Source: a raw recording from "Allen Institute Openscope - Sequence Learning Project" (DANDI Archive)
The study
Head-fixed mice on a running wheel passively watch three 2 s greyscale natural movie clips (A, B, C) while two-photon microscopy images four visual cortical areas at two depths each. Sessions before, during and after training on the fixed order A-B-C ask whether neurons come to predict a learned sequence, and whether this is common to several areas.

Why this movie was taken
It is one excerpt of many, not chosen for its content, from the random-order block after 500 A-B-C repeats in a training session (no earlier one on record), 65 min in. Awake male mouse 686381, 119 days, Cux2-CreERT2;Camk2a-tTA;Ai93: GCaMP6f in upper-layer excitatory neurons, brighter when a cell fires. Area LM, 187 µm deep, one plane. Left: fluorescence. Right: dF/F against each pixel's clip median, 0 to +43%; flickering speckle is noise. 142 frames, about 0.42 s apart (4 raw frames averaged), 59.33 s; 1.21 µm pixels; motion-corrected, smoothed. Onsets (s): A 0.8, 6.8, 30.8, 44.8, 48.8, 52.8, 56.8; B 22.8, 24.8, 32.8, 34.8; C 4.8, 10.8, 12.8, 14.8, 18.8, 20.8, 42.8; grey -1.2, 2.8, 8.8, 16.8, 26.8, 28.8, 36.8, 38.8, 40.8, 46.8, 50.8, 54.8, 58.8. Running: 1-3 cm/s at 15-21 s, 4 from 57 s, otherwise 0.

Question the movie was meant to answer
Which cells, if any, change brightness, when, and does this relate to the clips, grey screen or running?

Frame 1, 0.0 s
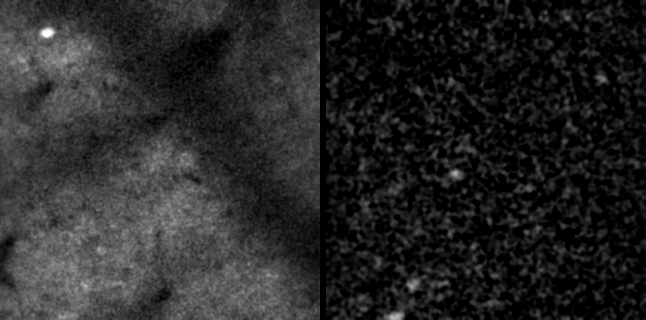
This is a patch of layer 2/3 in LM, a higher visual area that receives much of its input from V1. Its excitatory neurons express GCaMP6f: spikes open calcium channels, calcium binds the sensor, and fluorescence rises quickly, then fades over some hundreds of milliseconds, so each 0.42 s frame blurs individual spikes together. The diffuse glow is mostly neuropil, the mesh of dendrites and axons, in which few cell bodies stand out. Broad dark bands are probably shadows of surface vessels, and the small dark gaps vessels crossing the plane. In other work, upper-layer visual neurons fire sparsely and selectively; here, randomly ordered clips test whether cells follow a clip's content or carry some trace of the trained A-B-C order.

The mouse is standing still, 1.2 s into grey screen. The network is mostly quiet, but a few compact, roughly soma-sized spots exceed their medians: one near the centre of the tissue, two near its lower edge, and a fainter one beside the dark band. These are probably neurons firing spontaneously or decaying after an earlier stimulus; one frame cannot separate these. The brightest body in the fluorescence shows no matching dF/F rise, so it is near its usual level, perhaps a cell with chronically high calcium.

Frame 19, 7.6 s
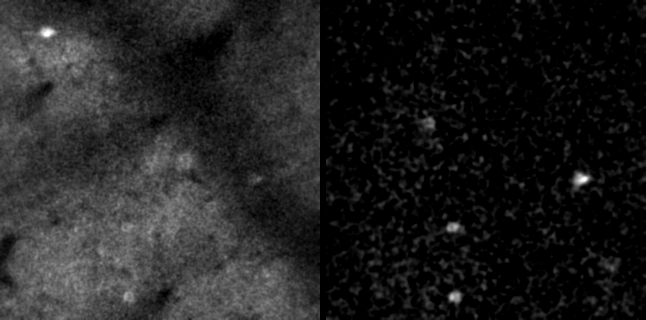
Small, largely different groups of LM neurons are responding to A and C, as expected if each cell prefers particular features of the clips. About 0.5 s into the first A, calcium rose strongly in a cell below the brightest body and another beside the small dark vessel near the lower edge, with weaker rises elsewhere; late in A, two other cells took over, one in the lower tissue and one in the upper. Now, about 0.8 s into the next A, the lower cell is active again, and so are two of the weaker responders: one in the upper part of the tissue and one across the broad dark band. The strong upper cell is not, so responses vary between repeats.

The grey gap was not silent. At 4.2 s a neuron near the lower edge fired, joined at 4.6 s by a central neuron beside the dark band, probably spontaneously. The central one was still up 0.2 s into C, when two further cells, one below and beside the brightest body and one in the central group, had just risen and are the better candidates for responses to C. By 1.5 s these had faded, and others had risen, probably to later scenes. The mouse stayed still, so running cannot explain this. Two A repeats suggest clip tuning; they do not show sequence prediction.

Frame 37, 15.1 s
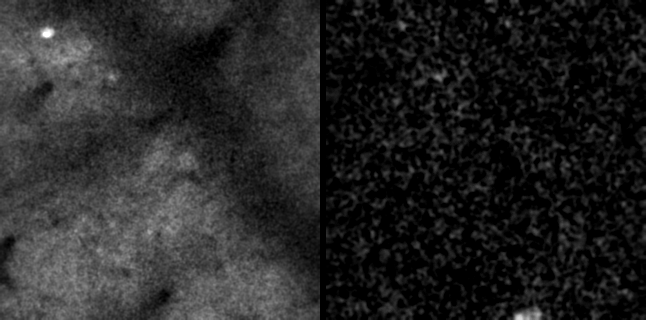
LM is encoding C through brief firing in a few cells, and their response weakens as C repeats. As A gave way to grey, two late-A cells fired at 8.4 s, the same pair as late in the first A. A lower-corner cell then fired 0.5 s into grey, where it had risen weakly after the earlier A too, so the screen going grey may drive it. Late in the gap a weak rise appeared at the margin of the brightest body.

As C began at 10.8 s, the cell below and beside that body fired strongly within the first 0.1-0.6 s, with the central-group cell that had also risen at the first C. By 1.8 s both were nearly dark and two different cells were up, the same late pair as in the first C, as expected if successive scenes drive different neurons.

In the next C, without a gap, the upper cell rises less than half as much (17% against about 40%), and now, 0.3 s into the third C in a row, only 10%; the central-group cell hardly responds. That fits adaptation to repetition, although a lower-edge cell and, more weakly, the late pair still respond. Running is only just starting and cannot explain the earlier responses.

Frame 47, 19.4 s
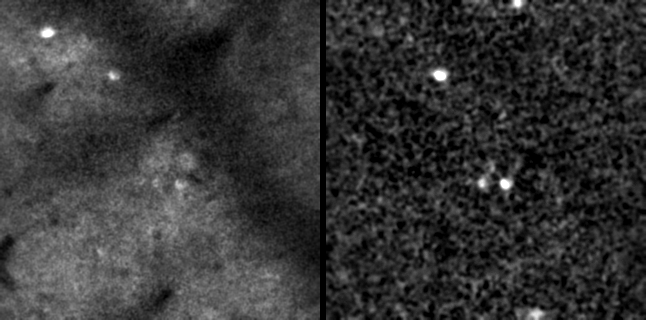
C again recruits LM cells at fixed phases. At 16.4 s, 1.6 s into the previous C, the late pair, one toward the lower edge and one across the dark band, fired as late in every C so far. In the new C the cell below and beside the brightest body is back at full strength from 0.1 s, and still bright at 19.4 s, 0.6 s in; the central-group cell at its side of the pair returns too. Both were weak after back-to-back Cs, so a grey gap seems to restore them.

Grey has its own activity. At 17.3 s, 0.5 s into grey, the lower-corner cell is bright, with a thin process attached, probably a dendrite sharing its calcium rise. It fired at this phase after both earlier clip-to-grey changes, so it probably responds to the clip ending or grey beginning. It stays bright to 18.1 s, longer than before, perhaps because the mouse is now running slowly. By 18.5 s two central cells have risen before C begins. One stays bright at 19.4 s, so C did not start its activity; random order argues against reading it as prediction. The diffuse rise also covers the vessel shadows, so scattered fluorescence or screen light may add to any shared input.

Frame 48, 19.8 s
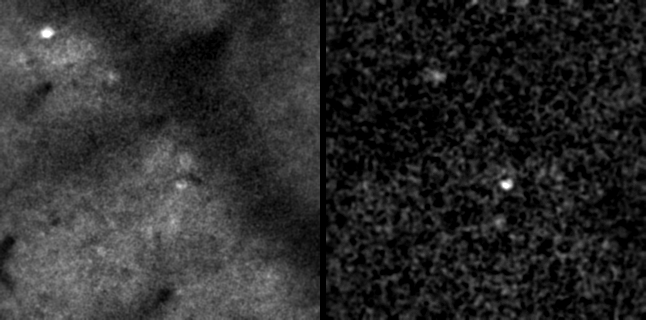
The C-opening cell has stopped firing, or nearly so, and is clearing its calcium. The neuron below and beside the brightest body, up since 0.1 s into C, falls from a strong signal at 0.6 s to a faint, ragged remnant at 1.0 s. GCaMP6f usually decays over a few hundred milliseconds, so this fits a short burst tied to the clip's opening. The cells at the upper and lower edges and the left of the central pair also drop to near their medians.

The right central cell remains bright. Having been up since before C, it has outlasted a single brief transient, so it is probably still firing, independently of the clip's start.

The diffuse signal has also eased. Slow running continues, so running alone does not explain these losses. The vessels and the brightest body hold their places to well under a micrometre, making movement within the plane an unlikely explanation.

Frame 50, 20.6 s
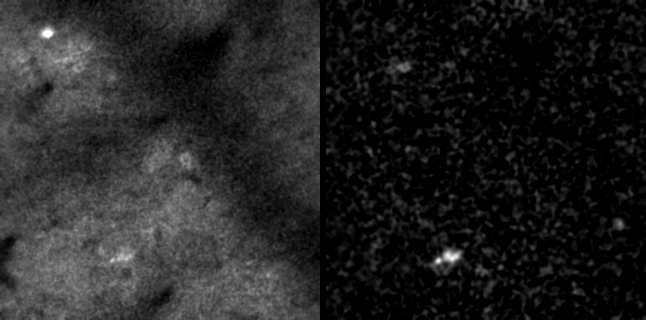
Activity in LM passes to its late-C pair as the fifth C nears its end. The right central cell, active since before C began, has now stopped firing: its calcium is faint by 20.2 s and near its median at 20.6 s, a drop quick enough for ordinary GCaMP6f decay. Its sustained activity was therefore a bout, not a lasting change.

A neuron toward the lower edge, barely raised at 20.2 s, is strongly bright at 20.6 s, 1.8 s into C, so it probably fired a burst within about 0.4 s. The smaller spot beside it, also there at 16.4 s, may be its dendrite or a neighbouring cell. A cell across the broad dark band is weakly up in both frames.

These two cells have now risen 1.4-1.9 s into all five Cs so far, with differing strength, after grey as well as after another C. A late scene of C probably drives them, whichever clip came before. The next C starts at 20.8 s, so this is not a response to that onset. The diffuse signal dims further despite slow running, so the burst is local.

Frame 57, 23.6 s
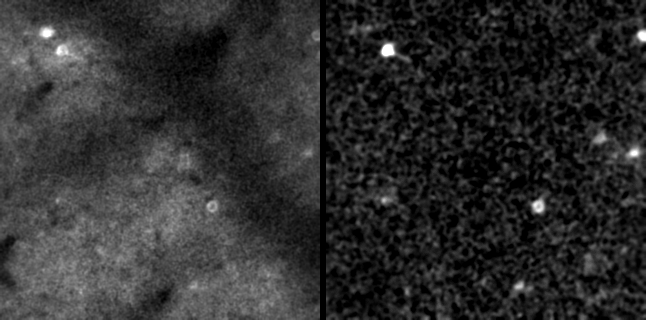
The C responses recur, and then the first B of this excerpt recruits a largely different group of LM neurons. At 21.0 s, 0.2 s into the sixth C, two upper cells are strongly active. The one nearer the brightest body was already faintly up before onset, so C may not have started its activity, and is near its median by 21.5 s. The other is the C-opening cell, at full strength although C has just followed C; it weakened over the earlier run of Cs, so adaptation is not consistent. It fades by 21.9 s, when the patch is almost silent.

By 22.3-22.7 s, 1.5-1.9 s into C, the lower-edge cell and the one across the dark band rise again, as late in all earlier Cs, so a late C scene very probably drives them.

B begins at 22.8 s, yet the patch is quiet at 23.1 s. By 23.6 s, a cell just below the brightest body fires strongly with a probable dendrite, a ring-shaped soma (nucleus excluding GCaMP) lights below the central pair, and others rise beyond the dark band. The mouse is now still, so running is not the cause, but one B cannot establish tuning.

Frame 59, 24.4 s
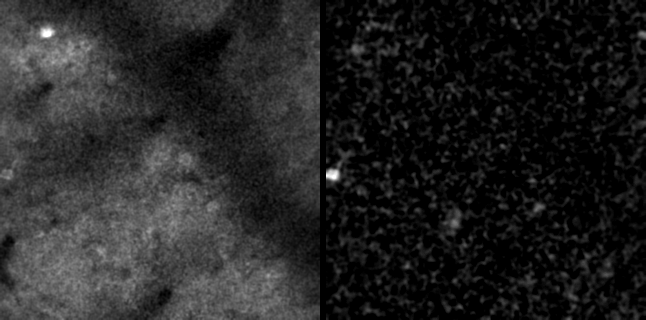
The early-B group of LM neurons is falling quiet as others fire in turn, so B, like C, drives brief, staggered activity. The cell just below the brightest body and the ring-shaped soma below the central pair dim at 24.0 s and are close to their medians by 24.4 s, as expected if firing ended and calcium is being cleared. The cell at the upper edge beyond the dark band stays bright at 24.0 s before nearly vanishing, so it probably fired longer.

At 24.0 s, 1.2 s into B, a small spot at the margin of the brightest body and a neuron toward the lower corner rise, then fall within a frame, which suggests short bursts. The spot is off-centre from the bright body, so it may be a separate cell or process lying against it. By 24.4 s, a cell at the patch's edge fires strongly, with a faint possible process, while the diffuse signal dims.

The mouse is still, so running is not responsible. Later scenes of B may drive these cells; the next B, at 24.8 s, offers a test.

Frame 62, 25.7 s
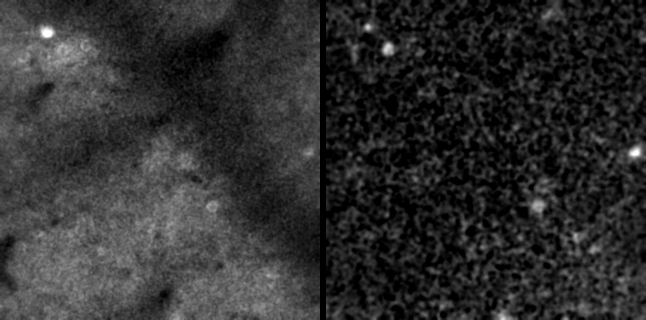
The second B drives an early group of LM neurons at nearly the same clip phase as the first, strengthening the case that a scene within B recruits them. The patch-edge cell stops firing as the first B ends: its calcium is much lower at 24.8 s and gone by 25.2 s. The patch is then almost silent 0.4 s into the second B, as it was 0.3 s into the first.

By 25.7 s, 0.9 s in, the ring-shaped soma below the central pair rises again, with the cell just below the brightest body and one across the dark band. All three sit where the first B's responders did, while the C-opening cell nearby stays at its median. The small spot on the brightest body's margin also returns, about when it did in the first B, so it is probably a cell or process firing there.

The delay suggests scene content rather than clip onset. The diffuse signal rises slightly too, over vessel shadows as well as tissue, so it cannot be read simply as shared input. The mouse is still, and these cells respond although B-B breaks the trained order.

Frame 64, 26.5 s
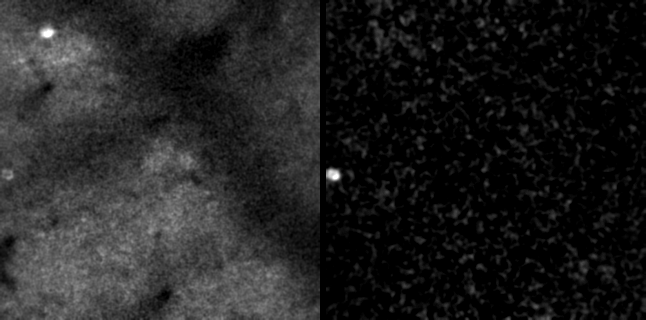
LM replays the later part of its B response. In the first B, a neuron toward the lower corner fired at 1.2 s and the patch-edge cell at 1.6 s. In this second B, the lower-corner neuron is strongly active at 26.1 s (1.3 s in), and by 26.5 s (1.7 s in) a ring-shaped soma at the patch edge, the same cell by position, is the only one clearly firing. Its abrupt rise suggests a burst within one frame interval.

The early group hands over on schedule: the ring-shaped soma below the central pair and the cell across the dark band are fading at 26.1 s and near their medians by 26.5 s. The diffuse signal also dims, as late in the first B, but the vessel shadows dim with it, so scattered fluorescence or screen light may contribute as much as falling shared input.

The first B followed C and this one followed B, so scene content explains this order better than sequence prediction. The edge cell fires before grey begins at 26.8 s, and the mouse is still. Two repeats remain few.

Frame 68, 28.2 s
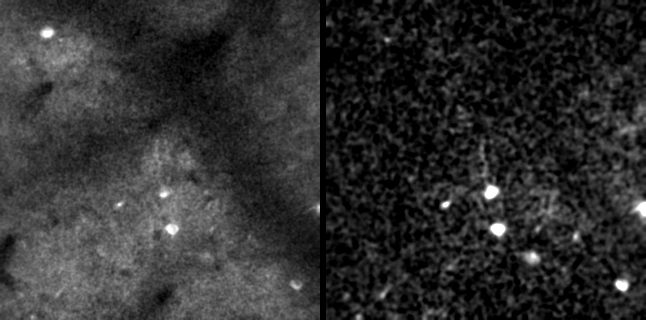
LM goes quiet when B ends, then erupts into synchronous firing under an unchanging grey screen. The patch-edge cell's calcium is almost cleared by 26.9 s, 0.1 s into grey. By 27.4 s only the lower-corner cell is up, weakly, 0.6 s into grey, as after each earlier change from clip to grey. At 27.8 s a central neuron begins to rise, with two smaller spots nearby. By 28.2 s, 1.4 s into grey, it and the soma below it are strongly active, along with cells in the lower corner and at the far edge across the dark band. A thin line above the upper soma is probably its dendrite sharing the calcium rise.

No stimulus change or running marks this event, and its delay makes a simple offset response unlikely. I suspect a spontaneous, state-related population event, perhaps arousal or an unmeasured movement. The diffuse signal rises by about 5% over tissue and vessel shadows alike while the screen is constant, as scattered fluorescence from many active processes would. The tissue holds its place in the plane, so the local rises are probably firing. C would follow B in the trained order, but one event cannot show expectation.

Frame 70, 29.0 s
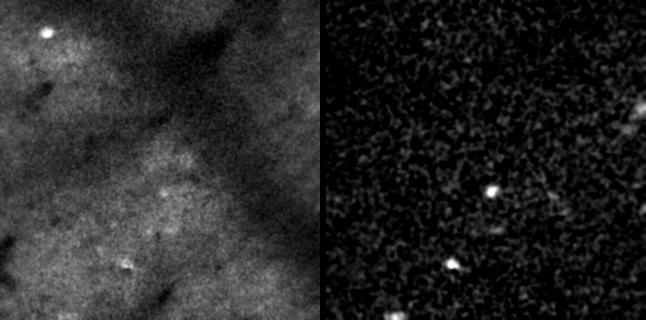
The synchronous event is breaking up into staggered firing, which fits a brief shared drive more than a lasting change in network state. By 28.6 s, the soma below the central neuron, the lower-corner cell and the small spot beside the pair have collapsed to faint traces or to their medians, and the far-edge cell is lower too. Such steep losses fit ended bursts and calcium clearance. A second set, including a soma beside the central pair and cells beyond the dark band, is up at 28.6 s and mostly fading by 29.0 s.

The central neuron stays bright through 29.0 s, longer than one brief burst should last, so it probably keeps firing. Its persistence, with the tissue in place, argues against a focus change explaining the losses. Two other neurons, one below and beside the pair and one at the lower edge, are already up at 28.6 s and stronger at 29.0 s. The first lies against the late-C responder but is slightly displaced from it, so it is probably a neighbour.

These rises begin before the second grey period at 28.8 s, which changes nothing on the screen, and the mouse is still. The activity is therefore probably internally generated.

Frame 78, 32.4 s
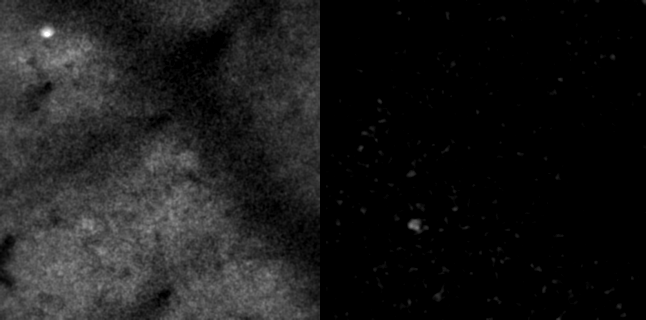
The spontaneous event in LM ends, and A then recruits its familiar cells in turn. By 29.5 s the central neuron and the one below and beside it are at or near their medians, and the lower-edge cell is only faintly up, so even the longer bout was transient. At 30.3 s, still in grey, a neuron at the patch's edge fires strongly with a short probable process and is nearly dark by 30.7 s, which fits one brief spontaneous burst.

At 31.1 s, 0.3 s into A, a cell to one side of the central group rises along with the diffuse signal, which was already climbing, so A may not have started that. At 31.6 s, 0.8 s in, the soma beside the small lower vessel, an upper cell and a cell across the dark band rise together, the same three as 0.8 s into the previous A. They are gone or faint by 32.0 s. At 32.4 s, 1.6 s into A, the lower-tissue soma that fired late in both earlier As rises moderately while the diffuse signal is unusually dim. A thus seems to drive a fixed order of cells, now in three showings after grey or C. The mouse is still.

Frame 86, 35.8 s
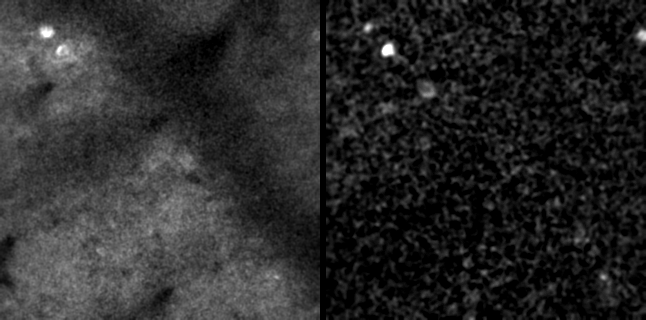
LM repeats its staggered B response twice more, which makes a case for tuning to B's scenes. The last A responder fades to a faint trace as the third B begins, with almost nothing else active. By 33.7 s, 0.9 s in, the cell just below the brightest body and the far-edge cell across the dark band fire strongly, then dim at 34.1 s. At 34.5 s, 1.7 s in, the patch-edge cell bursts, with a probable process, as late in both earlier Bs.

In the fourth B, the cell below the brightest body is already rising at 0.5 s and strong at 1.0 s, its ring shape marking it as a soma. The far-edge cell joins it, with weaker rises in another ring-shaped soma nearby and around the brightest body. The ring-shaped soma below the central pair does not clearly respond this time, so reliability differs between cells.

These Bs have followed C, B, A and B, yet the core response persists, including after the trained A-B transition, with no visible anticipatory burst. Scene content explains this better than prediction. The mouse is still; the raised neuropil may reflect shared input.

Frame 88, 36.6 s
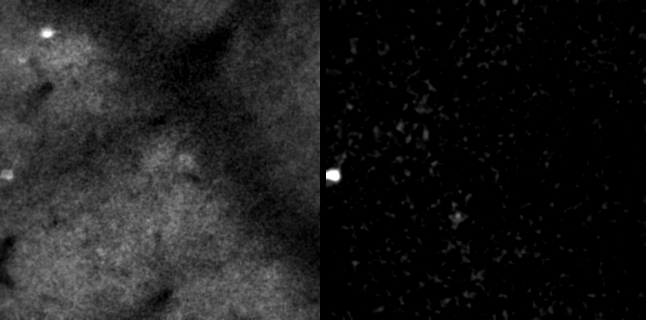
LM completes its fourth B response in the familiar order, ending with the patch-edge cell, which has now fired late in every B shown. By 36.2 s, 1.4 s into B, calcium in the cell just below the brightest body and in the far-edge cell has dropped steeply, while the neuron toward the lower corner strengthens, close to its phase in the first two Bs.

An elongated structure on the other side of the brightest body, probably a soma with a process, rises at 36.2 s and is dark by 36.6 s. It lies about 100 µm from the C-opening cell, so it is a different neuron. Faint rises in the same place about 0.9-1.3 s into earlier Bs suggest that it too belongs to the B group.

At 36.6 s, 1.8 s in, the patch-edge cell is strongly active almost alone, with only a faint hint of a rise one frame earlier, so its burst probably began near 36.2 s. The diffuse signal dims sharply again, vessel shadows included, so this need not mean falling input. The recurring phase across different preceding clips, in a still mouse, favours scene tuning over anticipation of grey.

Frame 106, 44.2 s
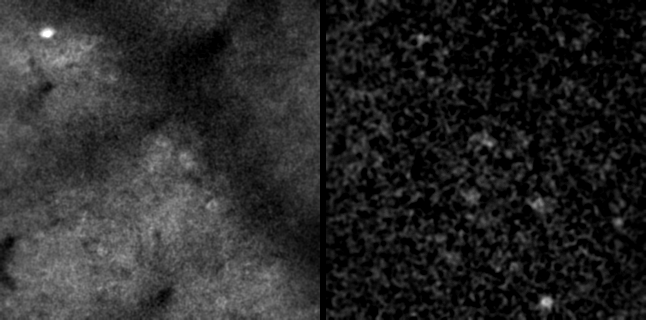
LM stays mostly quiet through six seconds of grey, with scattered bursts, until C recruits only part of its usual group. The patch-edge cell has cleared its calcium by 37.9 s. The lower-corner cell rises weakly 0.7-1.1 s into the first grey, as after earlier clips, but not at the two later grey onsets, where nothing changes on screen; it probably responds to the clip ending. Other bursts look spontaneous: a lower-tissue neuron at 38.3-39.1 s, a strong lower-edge cell at 39.1 s, and the central neuron beside the dark band, strongly, at 41.2 s. No synchronous event like the one at 28.2 s appears, so grey alone does not reliably trigger one.

At 42.5 s, about 0.3 s before C, a soma in the lower centre fires with two weaker cells, then fades as C begins. It did not fire before earlier clips, so I would not call it anticipation. The C-opening cell and its central partner stay silent this time, though C follows grey, so their response can fail. By 44.2 s, 1.4 s in, the late-C pair begins to rise, with a ring-shaped soma beside the dark band and, more strongly, a different cell toward the lower edge. The mouse is still.

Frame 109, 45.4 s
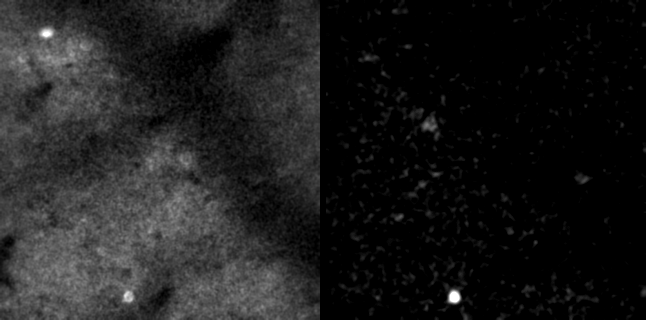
LM switches from a late-C group to A-responsive neurons, with near-silence between. At 44.6 s, 1.8 s into C, a neuron toward the lower edge fires strongly with a smaller bright spot beside it, probably its dendrite. It is the late-C responder by place, form and phase, and has now fired late in all seven Cs, unlike the neighbouring cell active at 44.2 s, which is already fading. Weaker rises appear near the brightest body and at the patch's edge. By 45.0 s, 0.2 s into A, only faint traces remain, including the cell directly below the brightest body that fired in the first A.

At 45.4 s, 0.6 s into A, the soma beside the small dark vessel near the lower edge lights up as a ring, with faint rises in its usual partners, the upper cell and the one across the dark band. It has fired early in all four As so far, after grey or C, so tuning to an early A scene is the simpler explanation. C-A would be familiar from the repeated sequence, but this cell shows no rise before A. The diffuse signal dims, most of all over the vessel shadows, so this is not purely neuropil. The mouse is still.

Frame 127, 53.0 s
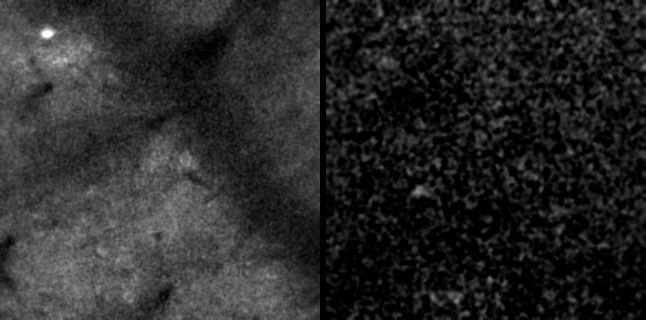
LM repeats its A response in what is by position a consistent group of neurons, with mostly quiet grey between. The late-A soma in the lower tissue is weakly up at 46.3-46.7 s, 1.5-1.9 s into A, as late in every earlier A. At 47.1 s, 0.3 s into grey, the lower-corner cell fires strongly, as after earlier clips.

At 49.2 s, 0.4 s into the next A, the neuron to one side of the central group fires, while the soma beside the small lower vessel rises weakly, earlier in the clip than its 45.4 s peak. At 50.5 s, 1.7 s in, a cell below the brightest body is the strongest, and the late-A soma is only faintly up, so its timing repeats while its size varies. The corner cell does not respond to the grey that follows, its first clear failure; an upper-edge neuron fires alone at 52.2 s. At 53.0 s, only 0.2 s into the next A, the side neuron and the vessel soma are both already faintly up.

No A-responsive cell rises clearly before A, and the mouse is still. The diffuse rise at both onsets also covers the vessel shadows, so screen light or scattered fluorescence may contribute beside visual input to neuropil.

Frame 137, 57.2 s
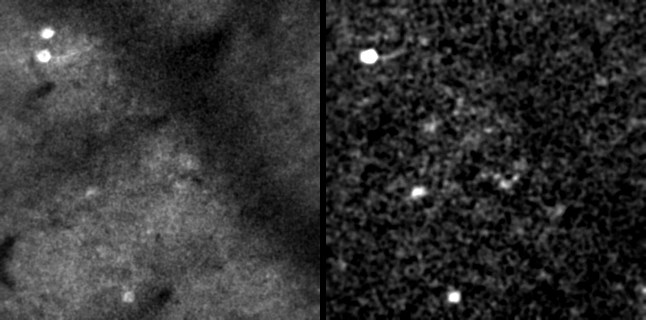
LM moves from a long bout in grey to a stronger early A response, just as running begins. At 53.4 s, 0.6 s into the previous A, its usual trio rises: the soma beside the lower vessel, the upper cell and, weakly, the one across the dark band. The patch is almost silent by 53.9 s. At 55.1 s, 0.3 s into grey, the lower-corner cell fires, as after most clips, and the central neuron beside the dark band begins a bout lasting until about 56.8 s. The soma below it joins strongly by 56.4 s, and both are faint, ragged remnants by 57.2 s. They are the two cells that rose together in grey at 18.5 s, not the pair in the 28.2 s event, which lies elsewhere. The upper one also fired in grey at 4.6 and 41.2 s, with no fixed delay, so internally driven firing is plausible.

At 57.2 s, 0.4 s into A, the side neuron and the soma beside the lower vessel return. The cell below the brightest body fires intensely, its dendrite probably sharing the calcium rise, as in the first A while still, but hardly at all in most As between. Running or arousal may therefore boost it, but one repeat cannot separate this from ordinary variability.

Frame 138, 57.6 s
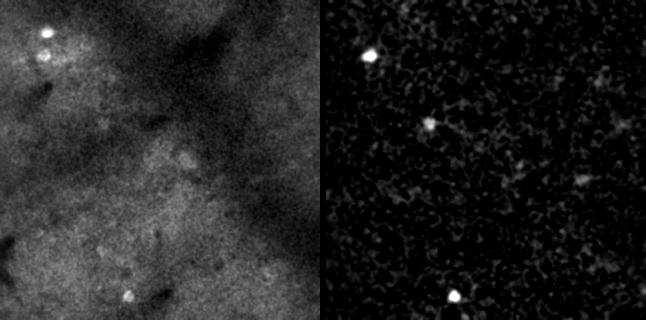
LM moves into the next stage of its A response, with one neuron falling silent as others take over. At 0.8 s into A, the side neuron that fires at the clip's opening has dropped close to its median. The cell below the brightest body is dimmer in fluorescence and its dendritic signal is gone, which suggests firing has slowed or stopped while its soma clears a large calcium load.

The soma beside the lower vessel stays strongly active. A neuron in the upper part of the tissue, weakly up before, now rises clearly, and a cell across the dark band rises weakly. This repeats the group seen at the same phase of A at 7.6 and 31.6 s, when the mouse was still, so scene content explains it better than running.

The diffuse signal dims although running continues, arguing against a general running-driven rise. The vessels stay in place to within about 0.3 µm, so movement within the plane does not explain the side neuron's abrupt loss.

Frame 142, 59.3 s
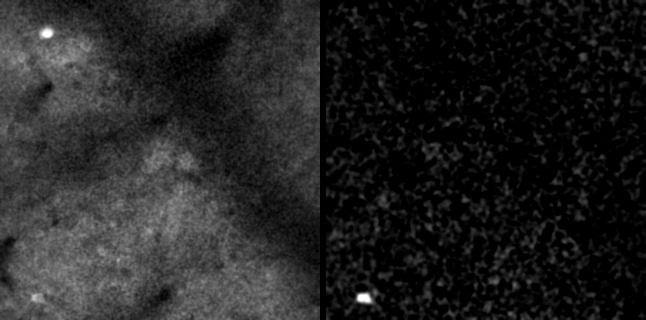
LM finishes its A response with another handover, then a grey-responsive neuron fires. By 58.1 s, 1.3 s into A, the soma beside the lower vessel, the upper neuron and the cell below the brightest body are at most faintly up, losses steep enough for ended bursts.

At 58.5 s, 1.7 s in, a soma in the lower tissue fires strongly, with a weaker cell across the dark band. The soma fades at 58.9 s as a probable dendrite becomes visible. By position it is the late-A cell of 2.5, 8.4, 32.4 and 46.3 s, here at its strongest, so late A is repeatable in time though not in size.

The lower-corner neuron is weakly up 0.1 s into grey and strong by 0.5 s. It has now risen within about a second of eight of the nine changes from clip to grey, never at the three grey-to-grey boundaries, so it very probably responds to the clip's end or the grey screen's appearance. A frame of 0.42 s is wide enough to hold the visual delay. Despite continued running, the rest of the patch is quiet, so running does not broadly activate these cells.

